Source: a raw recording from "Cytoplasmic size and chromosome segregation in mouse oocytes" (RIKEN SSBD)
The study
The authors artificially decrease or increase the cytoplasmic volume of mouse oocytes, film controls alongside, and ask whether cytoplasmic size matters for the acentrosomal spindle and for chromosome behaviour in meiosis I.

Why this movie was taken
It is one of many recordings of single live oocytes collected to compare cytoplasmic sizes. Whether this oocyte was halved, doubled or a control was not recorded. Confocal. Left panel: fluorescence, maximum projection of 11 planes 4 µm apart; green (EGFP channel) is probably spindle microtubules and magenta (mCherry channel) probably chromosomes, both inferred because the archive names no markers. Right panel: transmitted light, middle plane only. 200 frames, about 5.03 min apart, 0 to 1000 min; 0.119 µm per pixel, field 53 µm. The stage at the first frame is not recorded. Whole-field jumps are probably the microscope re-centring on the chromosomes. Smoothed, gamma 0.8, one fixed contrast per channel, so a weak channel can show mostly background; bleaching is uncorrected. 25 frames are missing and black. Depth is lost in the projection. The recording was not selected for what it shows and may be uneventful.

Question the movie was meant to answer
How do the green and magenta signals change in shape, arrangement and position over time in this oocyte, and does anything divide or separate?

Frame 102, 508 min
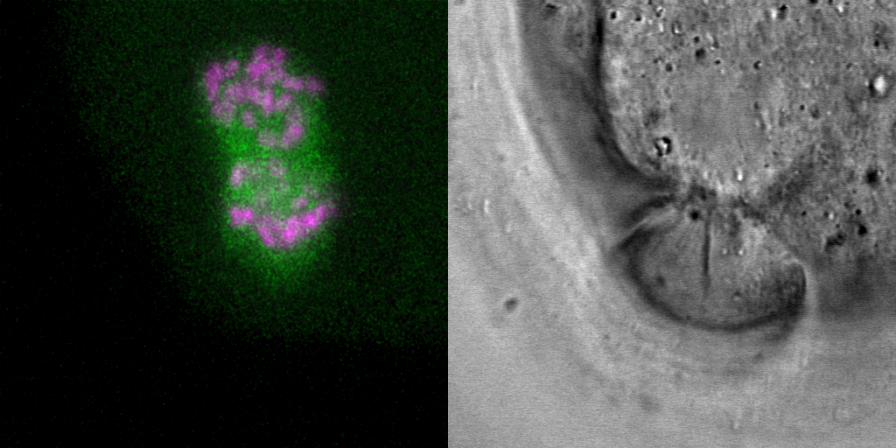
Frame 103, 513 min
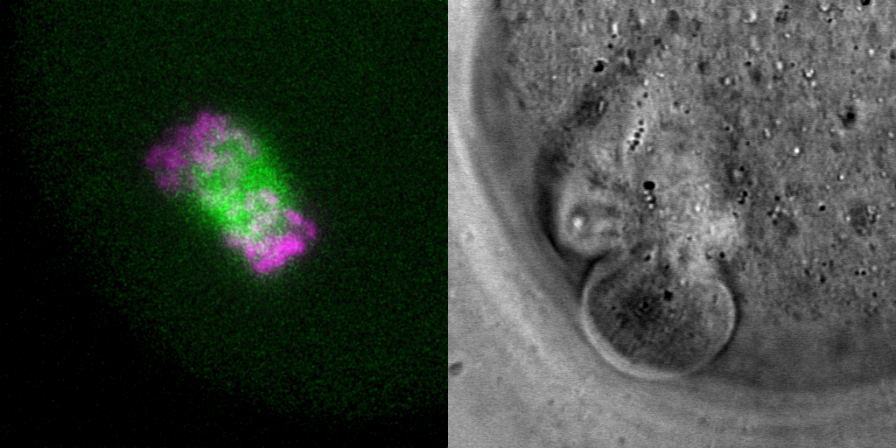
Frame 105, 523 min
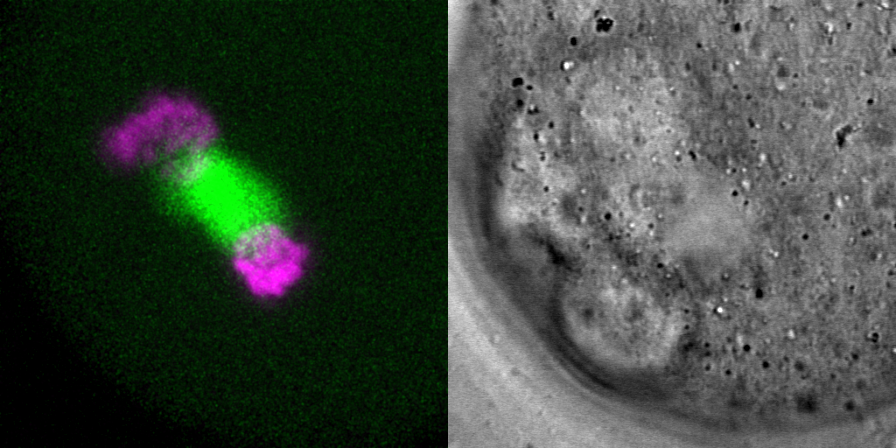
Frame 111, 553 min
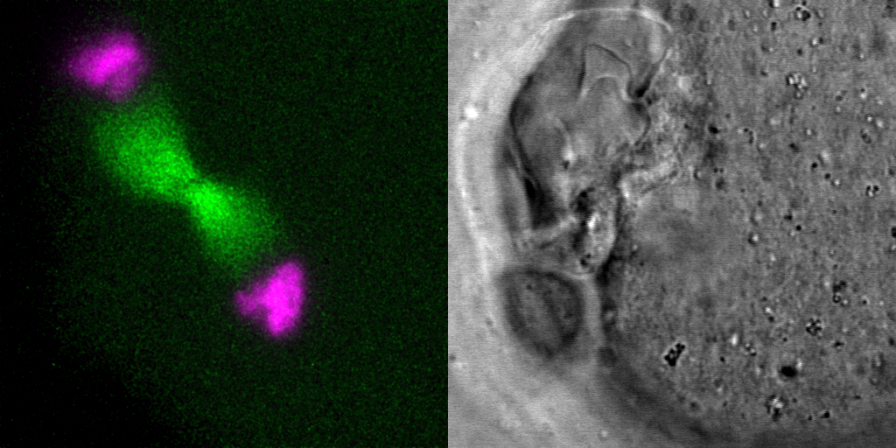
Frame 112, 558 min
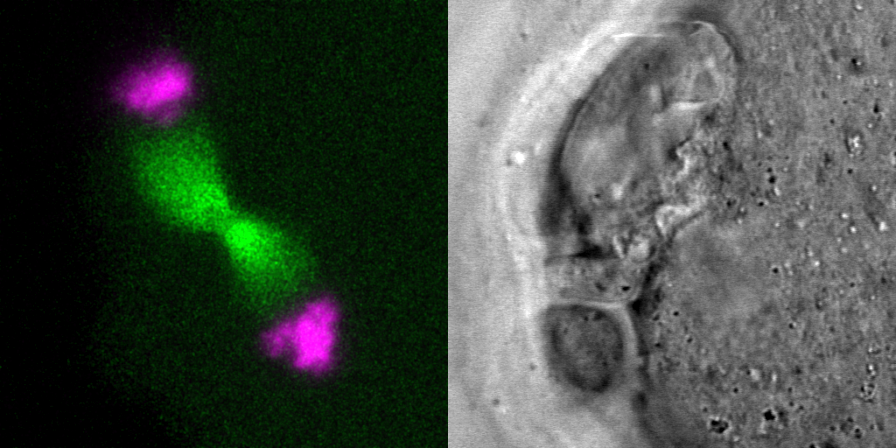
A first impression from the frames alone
The first cortical bulge forms by one chromosome set, but the other set enters the polar body and the bulge becomes a chromosome-free fragment. Seen: at 508 min, within about 5 min of homologue separation, a lobe about 20 µm wide with a pinched base protrudes next to the nearer set. By 513-523 min the spindle axis has turned, and by 553 min a second, pale lobe holds the opposite set while the waist lies at that lobe's base. The first lobe shrinks to about 10 µm and looks detached by 598 min. Established: chromatin and loss of CDK1 activity polarize the oocyte cortex, and the spindle end nearest the cortex is normally the one extruded. Inference: either both chromosome sets polarized nearby cortex and competed while the spindle lay almost parallel to it, or the spindle turned after the first site was chosen. The set that is kept may therefore not be fixed when the cortex first responds. Oocyte rotation or refocusing between frames is the main alternative.

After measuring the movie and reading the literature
Egg's first visible bulge ends up without chromosomes
In this one mouse egg the first bulge seen lay beside one chromosome set, but the other set was thrown out and that bulge was left as a small blob with no visible chromosomes that looks cut off.

Two tests this claim needs could not be run: whether the lower chromosome set lay at the lobe in depth, and whether the cortex was polarised by chromatin. Only a projection and one transmitted-light plane exist, with no cortical marker.

When a mouse oocyte completes meiosis I, one set of chromosomes is discarded in a polar body. Here the first lobe visible forms on the side of the set that is kept. At 503 min the sets are parting and no lobe is in the imaged plane. At 508 min a lobe about 21 x 14 µm lies below the lower set, 7.5 µm from it and 20.8 µm from the other, with the spindle end overlapping its neck in projection. Five minutes later the axis has turned by 30°, and a smaller second lobe is visible beside the upper set. Over the next 25 min the lower set and the first lobe separate to about 21 µm, and the upper set settles in the second lobe with the spindle waist at its base. From 513 min the first lobe has no detectable chromosomes. By 588-598 min it is about 10 x 14 µm and looks separate in the one plane.

Several measurements count against a simple account. The sets' projected distance falls from 13.7 to 11.8 µm at 508-513 min and the upper set dims, so the spindle was probably tilting. The lobe's neck is level with the lower set, not the midzone. The lobe does not shrink steadily. Tilt and refocusing could therefore have produced part of the apparent turn, and the order of the lobes may come from a shifted focal plane. In-plane rotation alone cannot explain the lobe's angle to the spindle changing from 20° to 120°.

Of four movies, two show two lobes with the losing one beside the kept set: this one and L30, a fused oocyte where both bulges appear together. Two have a chromosome-free body, this one and L45, where its origin is unclear. L27 is a counter-case.

The best explanation is symmetry breaking between two protrusions, known from meiosis II, where the losing protrusion collapses. The nearest meiosis I paper, in the passages read, describes two empty protrusions only for meiosis II. What is left as new is a meiosis I case, and in one oocyte a losing lobe that persists as a fragment. Polarisation, competition and abscission are inferred. The source paper's text was not available. The raw stack at frames 101-108 would decide the depth question.

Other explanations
1. A pressure bleb, or a lobe squeezed by the furrow, near the lower set by chance and later cut off. For: pinched neck level with the set and not the midzone, rounded shape, small chromosome-free vesicle in L45. Against: the spindle end overlaps the lobe at 508 min in projection; L30 has one bulge per set. About 23%.
2. Out-of-plane rotation or refocusing brings another cortical region into view. For: the focal plane changes at 101-102 and 104-105, set distance falls at 102-103 and the upper set dims. Against: the lobe is seen in every frame 102-108 while its distance to the lower set nearly triples in projection; in-plane rotation alone is excluded by the changing lobe angle. About 10% as the whole explanation.
3. Projection artefact: the lower set was never next to the lobe in depth. For: a projection over about 40 µm is compared with one transmitted-light plane. Against: the clear spindle zone reaches the lobe's neck in the transmitted plane itself at frame 102. About 7%.

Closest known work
Nearest: PMC8448345 (opened, passages), meiosis II. Two protrusions, one above each chromatid set; spontaneous symmetry breaking rotates the spindle; the protrusion over the internalised set collapses; the discarded set is not predetermined, but the extruded set tends to lie closer to the cortex beforehand (76.4% right bias). Left as new: a similar-looking sequence in meiosis I (2 of 4 movies here, one a fused oocyte), and a losing lobe that persists as a separate-looking body (1 of 4).
PMC6168559 (opened, long passages): meiosis I. Protrusion starts after anaphase onset; most spindles perpendicular; non-perpendicular spindles furrow early at the near cortex, or divide asymmetrically if one pole becomes anchored (n=13, Fig 8f). Two empty protrusions are described only for meiosis II in the passages read. The Fig 8f movie was not seen and may show a similar sequence.
PMC3179692 (opened, passages): meiosis II cap protrusion, one-sided midzone furrow, spindle rotation.
PMC3690527 (opened, passages): Cdc42-GTP cap over segregated homologues in anaphase I, two protrusions in anaphase II; first polar body can form without Cdc42.
PMC7341875 (opened, passages): protrusions versus wide bulges in meiosis I; no two-bulge competition in those passages.

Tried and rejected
Swap of the two sets: rejected by the steady brightness difference. In-plane rigid rotation as the whole cause: rejected by the lobe angle in the spindle frame. Chromosomes hidden in the lobe: none detected within the imaged stack from frame 103; the same measurement did detect chromatin overlapping the lobe at frame 102. Not excluded: out-of-plane tilt, a neck to the oocyte outside the imaged plane, an earlier second lobe out of focus. K-means splitting before frame 101 divides a single plate and was not used.

